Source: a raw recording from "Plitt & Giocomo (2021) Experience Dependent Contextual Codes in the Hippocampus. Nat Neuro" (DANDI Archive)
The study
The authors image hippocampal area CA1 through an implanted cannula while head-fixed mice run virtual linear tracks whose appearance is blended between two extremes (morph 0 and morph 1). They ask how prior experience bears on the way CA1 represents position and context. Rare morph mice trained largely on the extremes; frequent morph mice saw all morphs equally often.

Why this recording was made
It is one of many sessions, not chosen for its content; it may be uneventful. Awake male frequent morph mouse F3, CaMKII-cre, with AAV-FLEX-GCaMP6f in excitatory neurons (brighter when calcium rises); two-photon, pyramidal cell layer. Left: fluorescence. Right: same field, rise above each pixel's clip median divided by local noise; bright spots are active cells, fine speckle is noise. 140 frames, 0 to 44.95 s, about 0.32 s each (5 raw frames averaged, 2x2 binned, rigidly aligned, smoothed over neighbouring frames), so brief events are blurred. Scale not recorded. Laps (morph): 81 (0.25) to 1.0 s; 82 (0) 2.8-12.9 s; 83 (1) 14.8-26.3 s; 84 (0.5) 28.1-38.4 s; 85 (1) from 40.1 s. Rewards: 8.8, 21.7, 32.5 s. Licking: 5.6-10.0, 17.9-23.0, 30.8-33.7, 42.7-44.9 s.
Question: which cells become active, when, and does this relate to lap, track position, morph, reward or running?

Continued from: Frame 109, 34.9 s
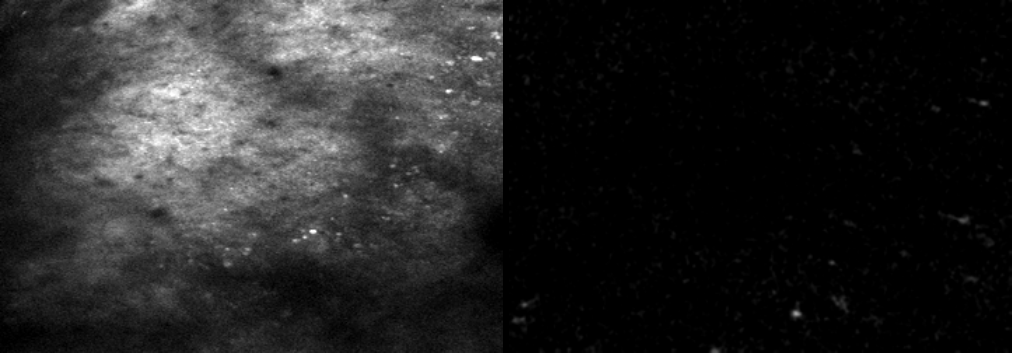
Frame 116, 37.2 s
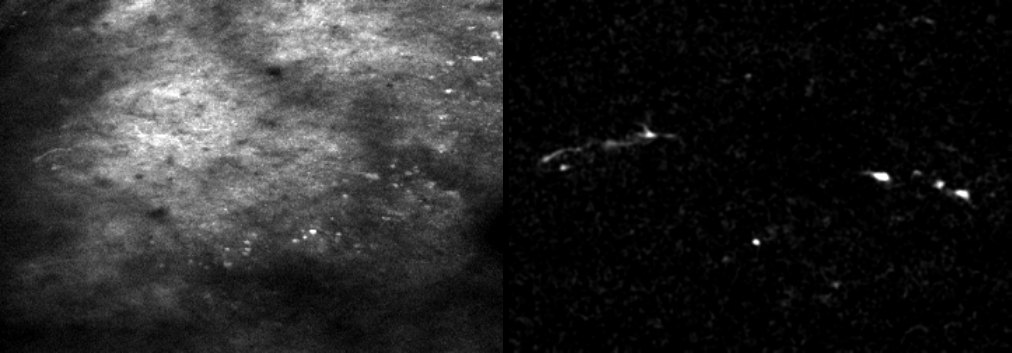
CA1 revives after licking for the third lap running, now late in lap 84 (morph 0.5). Most of the weak sites seen at 34.9 s fade by 35.6 s, so they were mostly not the start of it. Only an upper edge cell strengthens, and a near neighbour replaces it by 36.2 s. The mouse has been running at about 51 cm/s since 34 s, so the revival lags the return to running and speed alone does not set it.

By then an elongated soma with a process and two compact somata among the small bright bodies are strongly active. The left compact cell clears by 37.2 s while the right lingers. Three sites beside the elongated soma follow in turn from 36.5 s, the last two still rising. This staggering fits successive late-track fields better than one synchronous event. The central soma with a curved process that fired near 430 cm late in lap 83 also flashes at 36.2 s, near 320 cm, so it follows the post-reward run more than a fixed place.

A far-side soma lights up by 36.5 s, and its long process fills by 37.2 s. Spikes invade dendrites within milliseconds, so this delay probably reflects calcium building over repeated spikes, or a second cell's process. The far-side soma of late lap 83 lies elsewhere and is a different cell. This one was weakly active at 31.7 s, near 210 cm, so it too has fired at two places in one lap.

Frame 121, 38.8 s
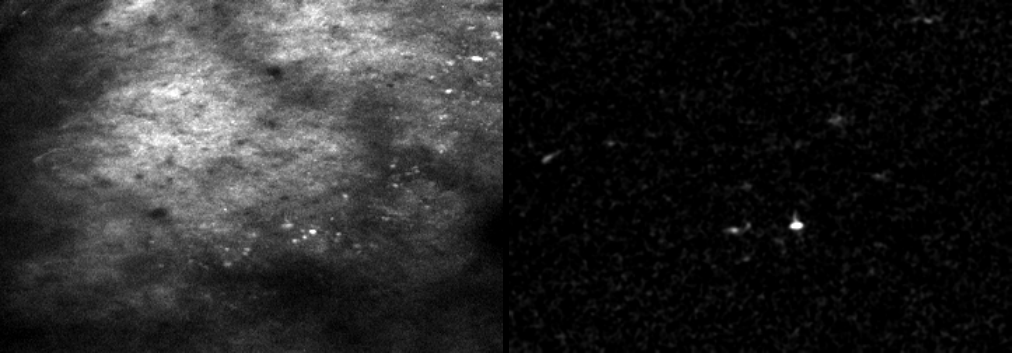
CA1 swaps its late-lap ensemble for a new cell as lap 84 (morph 0.5) ends at 38.4 s. The elongated soma is faint by 37.8 s; of its neighbours, the middle one clears by 38.2 s and the last, at the edge, by about 38.8 s. These falls begin before the lap's end, as in lap 83, so reaching the end did not trigger them.

On the far side, the soma loses calcium from 37.5 s while the distant end of its process brightens until about 37.8 s and is the last part still visible. That end is thick and drop-shaped, like a soma with its own tapering process, and it follows a separate time course. A second cell therefore probably supplies it, in line with my earlier alternative.

A soma with a short process, among the small bright bodies, is faint at 38.2 s and strong by 38.5 s, clear even in raw fluorescence; a weaker elongated site beside it joins. The cells that followed laps 81 and 82 are silent, and so are those that followed lap 83, so the gaps share no fixed opening so far.

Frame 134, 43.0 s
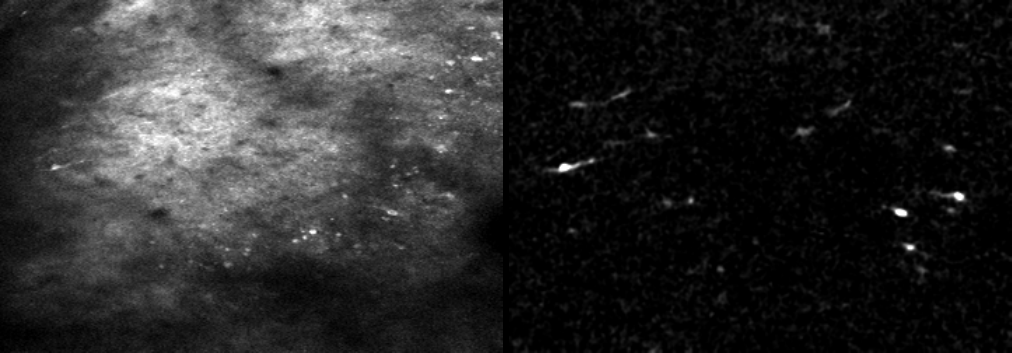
CA1 falls nearly silent across the start of lap 85 (morph 1, 40.1 s), then recruits a staggered group before licking begins at 42.7 s. The soma among the small bright bodies fades by 39.5 s. A central two-lobed site replaces it about 1.1 s after lap 84 ended, but it lies away from the central somata of all earlier gaps. The gaps after laps 83 and 84 therefore used other cells, and only the first two shared any. By 40.4 to 40.7 s nothing is active while the mouse runs at about 66 cm/s, so running alone does not drive this field.

From 41.1 s several cells are active, including an upper edge soma and a curved-process cell, both soon dim. Both fired late in lap 84 too, some 200 cm farther along, so they are not tied to one place. An edge cell with a process strengthens and persists, and by 43.0 s two neighbours fire strongly. On the far side, one cell hands over to the one just below, whose soma and process fill with calcium by 43.0 s.

That lower far-side soma has now fired at about 180 to 225 cm on all four laps, of morphs 0, 1, 0.5 and 1, which suits a place field shared across contexts. It began before licking, here and in lap 83, so licking did not start it, but it may reflect reward expectation or elapsed time. One of the two strong edge neighbours also fired in lap 83, near 145 cm, and on no lap of another morph.

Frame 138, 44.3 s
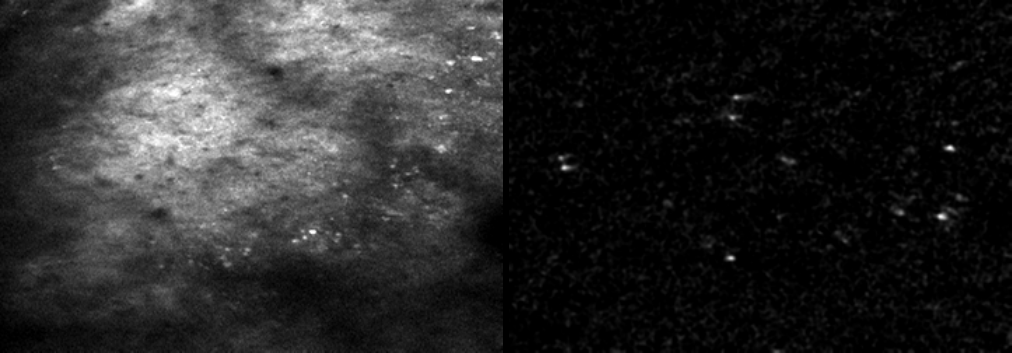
CA1 turns over its active cells during anticipatory licking in lap 85 (morph 1), as several strong bursts end and weaker cells take over. The bright far-side cell loses calcium from its process first, then its soma dims through 44.3 s, as a small site just above it rises from 44.0 s. The elongated far-side cell higher up peaks around 43.3 s and is nearly gone by 44.3 s. Three edge cells fade at different rates, but an upper neighbour strengthens by 43.3 s and stays active. By 44.3 s, another edge soma, two upper central sites and a compact lower soma have appeared, so this is a handover rather than a lull.

The two far-side cells are the ones that fired together in laps 82 and 83, and the lower one dims near 240 cm here as in lap 83. The upper edge neighbour also fired in lap 83, from about 200 to 265 cm against 180 to 255 cm now, and stayed silent at morphs 0 and 0.5. The first pair fits place fields shared by opposite morphs; the second fits a field tied to morph 1, on two laps only. Each lap reached this stretch at a similar time and with licking under way, so position, elapsed time and reward expectation remain entangled. No reward is recorded on this lap yet.

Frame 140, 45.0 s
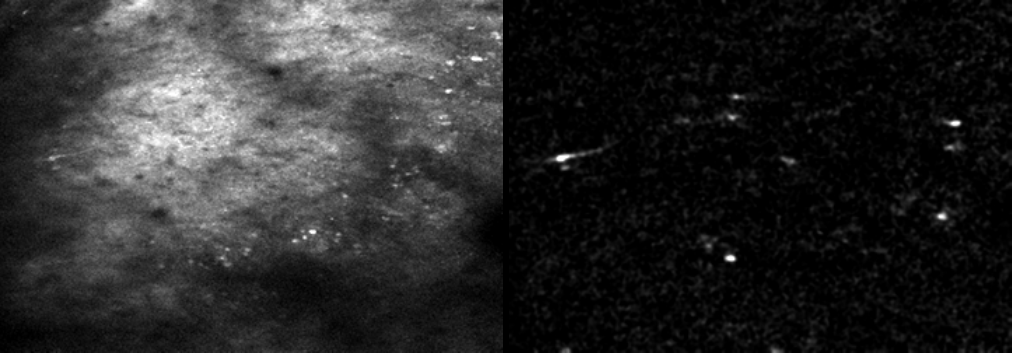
CA1 keeps recruiting pyramidal cells during anticipatory licking as the recording ends, 4.9 s into lap 85 (morph 1), still without a reward. On the far side, the small site that began rising at 44.0 s surges by 44.6 s, filling its soma and long process with calcium, while the cell just below dims. By 45.0 s the process stands out even in raw fluorescence, so repeated spiking is likely. The compact lower soma strengthens, and a new edge cell rises above one that is fading; the lower edge soma and the upper central pair stay active.

The far-side soma and long process that were bright 4 to 5 s into lap 82 (morph 0) belong to another cell, which has already fired and faded on this lap. This late one fired on no earlier lap.

Overall, the firing is sparse and staggered, as successive place fields would give, but only a minority of cells fired again on a later lap. Lulls around reward recurred on three laps, always with the mouse slowed to about 5 to 20 cm/s. Yet quiet spells also came at full speed, and five laps cannot separate position from time and expectation or establish morph tuning.

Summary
CA1 pyramidal cells turn entorhinal and CA3 input into sparse spiking; each burst lets in calcium that GCaMP6f reports with a lag of tenths of a second. Throughout the movie a few cells fired at a time, typically for one to two seconds, then handed over to others. Activity passed through successive small groups early in lap 82 (2.9-5.2 s), nearly stopped at 5.8 s, resumed by 6.8 s, thinned around reward (8.8 s) and revived as licking ended and running resumed (10.3-13.6 s). Lap 83 stayed active into licking, went silent by 22.6 s, just after reward, then recruited several cells nearly together at 25.2-25.5 s. Lap 84 began quietly (29.1 s), had few active cells around reward (32-33 s) and revived by 36.2 s. Lap 85 recruited cells before and during licking, ending with a far-side cell whose soma and process filled with calcium. The staggered order is what successive place fields would produce, but only about one site in five lit up more than once.

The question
The movie answers this partly. Which cells fire, and when, is clear: small, changing groups, mostly at the far side, near the edge and in the lower layer. Activity was low around all three rewards, across morphs 0, 1 and 0.5 (9.7, 22.6, 32.0 s), when the mouse had slowed to about 5-17 cm/s. Slowing is a likely contributor: in other work place cells fire far less in their fields during immobility than running (PMC13400744). It is not the whole account. The field was also nearly silent at 60 cm/s or more (5.8, 29.1, 40.5 s), lap 84 revived about 2 s after running resumed, and other recordings from the study do not all quieten at low speed. Reward delivery itself drew no population response. Position has direct but thin support: a far-side soma fired at about 180-225 cm on all four laps, whatever the morph, though always within 3-4 s of lap start and close to lick onset. Other cells fired at scattered positions. Morph tuning is only suggested: an elongated cell fired early in the laps of morph 0 and 0.5 but neither lap of morph 1, and an edge soma fired near 180-265 cm in both laps of morph 1 only.

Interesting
First, an edge cell, a central soma and an end-of-lap soma fired around the ends of laps 81 and 82 (0.6-3 and 12.3-14.9 s) and stayed silent around the ends of laps 83 and 84, when other cells fired. The first two laps were of similar morph (0.25 and 0), so CA1 may carry context into the gap, or the cells may simply have dropped out. Confidence that the same cells repeated is high, in the cause low; register cells across many gaps sorted by the lap before.

Second, the recruitment at 25.2-25.5 s was more clustered than other onsets and came during running at about 57 cm/s, near the track's end. Crowded late-track fields or resumed running explain it better than a rest-time ripple. Confidence in the clustering is moderate, in the cause low to moderate; record field potential with faster imaging.

Third, most processes lost calcium faster than their somata (half-decay about 0.55 against 0.75 s), whereas the far end of a far-side process outlasted a soma (37.5-38.8 s). Faster dendritic clearance probably explains the former, helped by their weaker signal, and a second cell the latter. Confidence is moderate for the pattern, low for mechanism; sparse labelling with fast soma-dendrite imaging would test it.

